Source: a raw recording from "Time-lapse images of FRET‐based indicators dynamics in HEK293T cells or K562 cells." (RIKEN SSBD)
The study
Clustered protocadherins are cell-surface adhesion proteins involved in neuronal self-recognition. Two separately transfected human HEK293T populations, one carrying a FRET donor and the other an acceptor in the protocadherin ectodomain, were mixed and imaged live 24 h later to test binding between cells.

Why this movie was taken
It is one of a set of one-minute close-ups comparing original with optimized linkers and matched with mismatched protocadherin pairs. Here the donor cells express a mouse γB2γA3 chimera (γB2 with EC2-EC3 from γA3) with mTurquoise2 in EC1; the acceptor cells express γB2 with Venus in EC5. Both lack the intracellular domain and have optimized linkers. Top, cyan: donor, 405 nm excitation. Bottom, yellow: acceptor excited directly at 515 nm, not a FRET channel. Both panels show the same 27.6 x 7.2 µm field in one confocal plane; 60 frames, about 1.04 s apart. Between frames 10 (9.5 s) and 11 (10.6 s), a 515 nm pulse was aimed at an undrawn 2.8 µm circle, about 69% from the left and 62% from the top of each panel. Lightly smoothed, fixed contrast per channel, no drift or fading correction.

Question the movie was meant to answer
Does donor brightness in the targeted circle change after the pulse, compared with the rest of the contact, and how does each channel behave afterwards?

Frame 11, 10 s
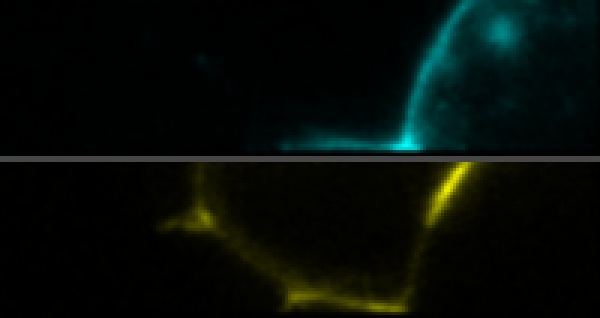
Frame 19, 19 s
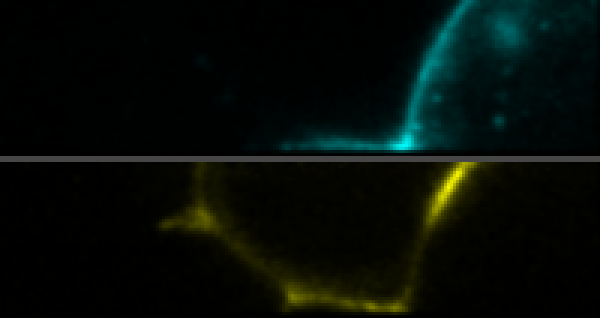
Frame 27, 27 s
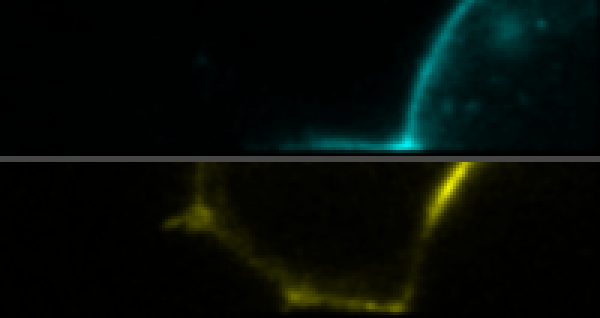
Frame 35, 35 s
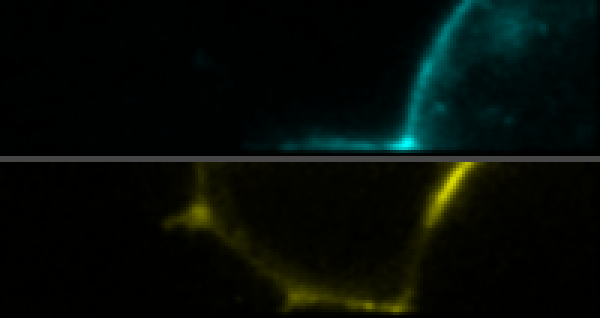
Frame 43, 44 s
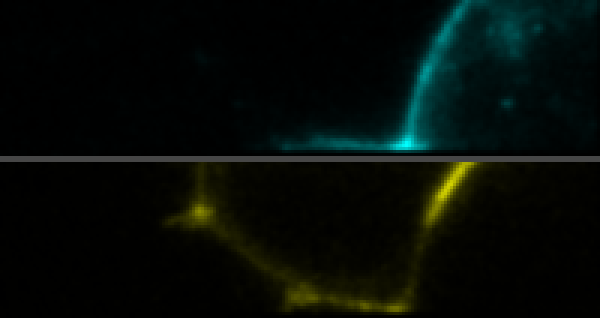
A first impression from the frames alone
The acceptor is enriched and almost non-exchanging at a mismatched contact, although it lacks its intracellular domain. Venus in the target drops by about 90% and stays near a tenth of its starting level for about 50 s. Corrected for fading, it rises only from about 12% to 16%. The upper boundary softens by 0.1-0.2 µm and then stalls, and the corner side does not visibly refill the gap either. The missing intracellular domain rules out anchoring through that domain, and the donor shows no large FRET release. Inference: something other than strong trans matching restrains the ectodomain, such as cis assembly, crowding, membrane folding, or weak or FRET-silent trans binding. My notes record equally poor recovery in two matched contacts, so recovery speed does not report matching.

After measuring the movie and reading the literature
Bleached adhesion protein barely refills at cell contacts
In all six cell contacts measured, a bleached patch of a tail-less cell-adhesion protein regained less than a tenth of what it had lost over about 50 seconds, in four contacts with a mismatched partner and two with a matched one; why the protein moves so little was not tested.

The control that would give this finding its meaning is missing: no non-adhesive protein, and no clean bleach of contact-free membrane, is in the dataset. What follows is a measurement; its cause is untested.

Clustered protocadherins hold cells together by matching. Here the neighbour carries a chimera that should not pair with the γB2 acceptor, and both lack the intracellular domain. One might expect the acceptor to drift freely through such a contact. Mostly it does not.

In the main movie the bleached stretch fell to 11% of its start and stood at 12% raw, about 15-18% after fading correction, 50 s later. Only 3-4% of the gap was regained, where simulated diffusion at 0.05 µm²/s regains 38% with the same measure. The result repeats in 6 of 6 contacts: four mismatched and two matched, none regaining 10% of the gap. Donor release separates the classes, 25% and 46% in matched contacts against 4-10% in mismatched ones; acceptor refilling does not clearly do so. Three of four mismatched contacts refilled slightly more than both matched ones, which this sample cannot judge.

Several measurements argue against total arrest. The residual rises in the first few frames in all six movies, and in four of six the outer parts lead, as a small mobile minority would. The half-bleached corner regains 31-44% after correction, perhaps through movement. Exchange during the unseen pulse could hide more mobile protein: the main reference drops 10%.

Anchoring through the deleted domain is excluded by construction. Ectodomain packing is plausible, because γB4 without its intracellular domain forms ordered arrays at HEK293 contacts. Non-specific trapping is also known: an E-cadherin mutant lacking its adhesive domain and tail is about 31% immobile in junctions. Two dim, partly bleached strips with little or no donor showed no clear recovery, one of them depending on the reference, so slowness may not be particular to contacts. Small donor steps in 4 of 4 mismatched contacts, beyond the null maximum in 3, keep weak trans binding or bystander FRET open.

The source paper used the bleach to compute FRET. By its legend Fig. 2d plots Venus after bleaching, but the text I read says nothing about mobility. I found no FRAP of clustered protocadherins in the openly licensed literature.

Verdict: a repeatable measurement, an ordinary extension of known stable assemblies, cause open. Following contact-free membrane, a lipid-anchored Venus and cis mutants for several minutes would settle it.

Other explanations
1. Weak or residual trans binding (the pair shares EC1 and EC4). For: donor/reference steps of 9.8, 6.3, 4.4 and 5.4% at 4 of 4 mismatched contacts, above the null maximum in 3 of 4; acceptor-donor correlation 0.98 in 190415_03. Against: the fall in the reference makes up 36-61% of each step; correlation only 0.31-0.67 at the other three mismatched contacts; the paper reports no FRET and segregation for different pairs; no heterophilic binding among natural isoforms tested. Bystander FRET or a Venus photoproduct could give such a step. About 0.15.
2. Hidden acceptor-acceptor (matched γB2) adhesion. For: what looks like an acceptor-acceptor contact is very bright in 190330_01; in the main movie acceptor falls at the corner where donor peaks. Against: no second acceptor membrane is resolved in the main contact. About 0.1.
3. Membrane folding or a poorly connected sheet. For: thick irregular contact in 190415_03. Against: smooth thin contact in the main movie. About 0.1.
4. Slow protein everywhere, not only at contacts. For: the strips above. Against: dim, partial bleaches, reference-dependent. About 0.1.
5. Artefact: light-induced crosslinking cannot be excluded; fading and sensitivity were tested. About 0.05.

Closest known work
Nearest: PMC11830823 (opened, passages): γB4 without the intracellular domain accumulates at HEK293 contacts in an ordered zigzag described as stably assembled. Same: tail-less γB protein, HEK cells, ectodomain-driven order. Different: matched contacts, electron tomography; no FRAP passage found. Left as new: a live measurement of near-arrest, including at contacts mismatched in EC2-EC3.

PMC8593154 (opened): source; same data; bleach used for FRET, no mobility analysis found.

PMC4728362 (opened, passages): E-cadherin FRAP. A mutant lacking EC1 and tail is still about 31% immobile at junctions, and any single interaction mutant falls to that level; tail-less protein recovers faster. Same: non-adhesive immobilization at contacts. Different: tail-less E-cadherin is mostly mobile.

PMC8901172 (opened, passages): no heterophilic trans binding between different isoforms; promiscuous cis binding; γB2 trans KD 21.8 µM.

PMC10544333 and PMC4660814 (opened, searched for FRAP terms): no match.

PMC2500017 (abstract only): restricted mobility of adhesion molecules at Drosophila septate junctions.

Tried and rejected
- Fading hiding recovery: three references agree in the main movie.
- Detection failure: simulated diffusion at 0.005-0.1 µm²/s is recovered by the same measure.
- Recovery as a clear matching readout: not supported; all six values are below 10%, though 4 against 2 cannot exclude a small difference.
- My earlier reading that the first rise is pure Venus photophysics and not edge-ordered: withdrawn. The outer fifths lead in 4 of 6 movies.
- Two-parameter diffusion fits: D usually at its upper bound; not relied on.
- Slower imaging fade on free membrane as a sign of exchange: inconsistent between movies.
- Excerpting or processing: one confocal plane, no projection, all 60 frames used, no identical frames. Averaging across the membrane could dilute the line; ridge contrast gives the same answer. Light smoothing and 8-bit scaling cannot erase recovery of tens of percent; 0.09% of main acceptor display pixels clip, 0.43% in 190417_02. The second of the pulse is unseen.
- Searches for FRAP of clustered protocadherins found none.

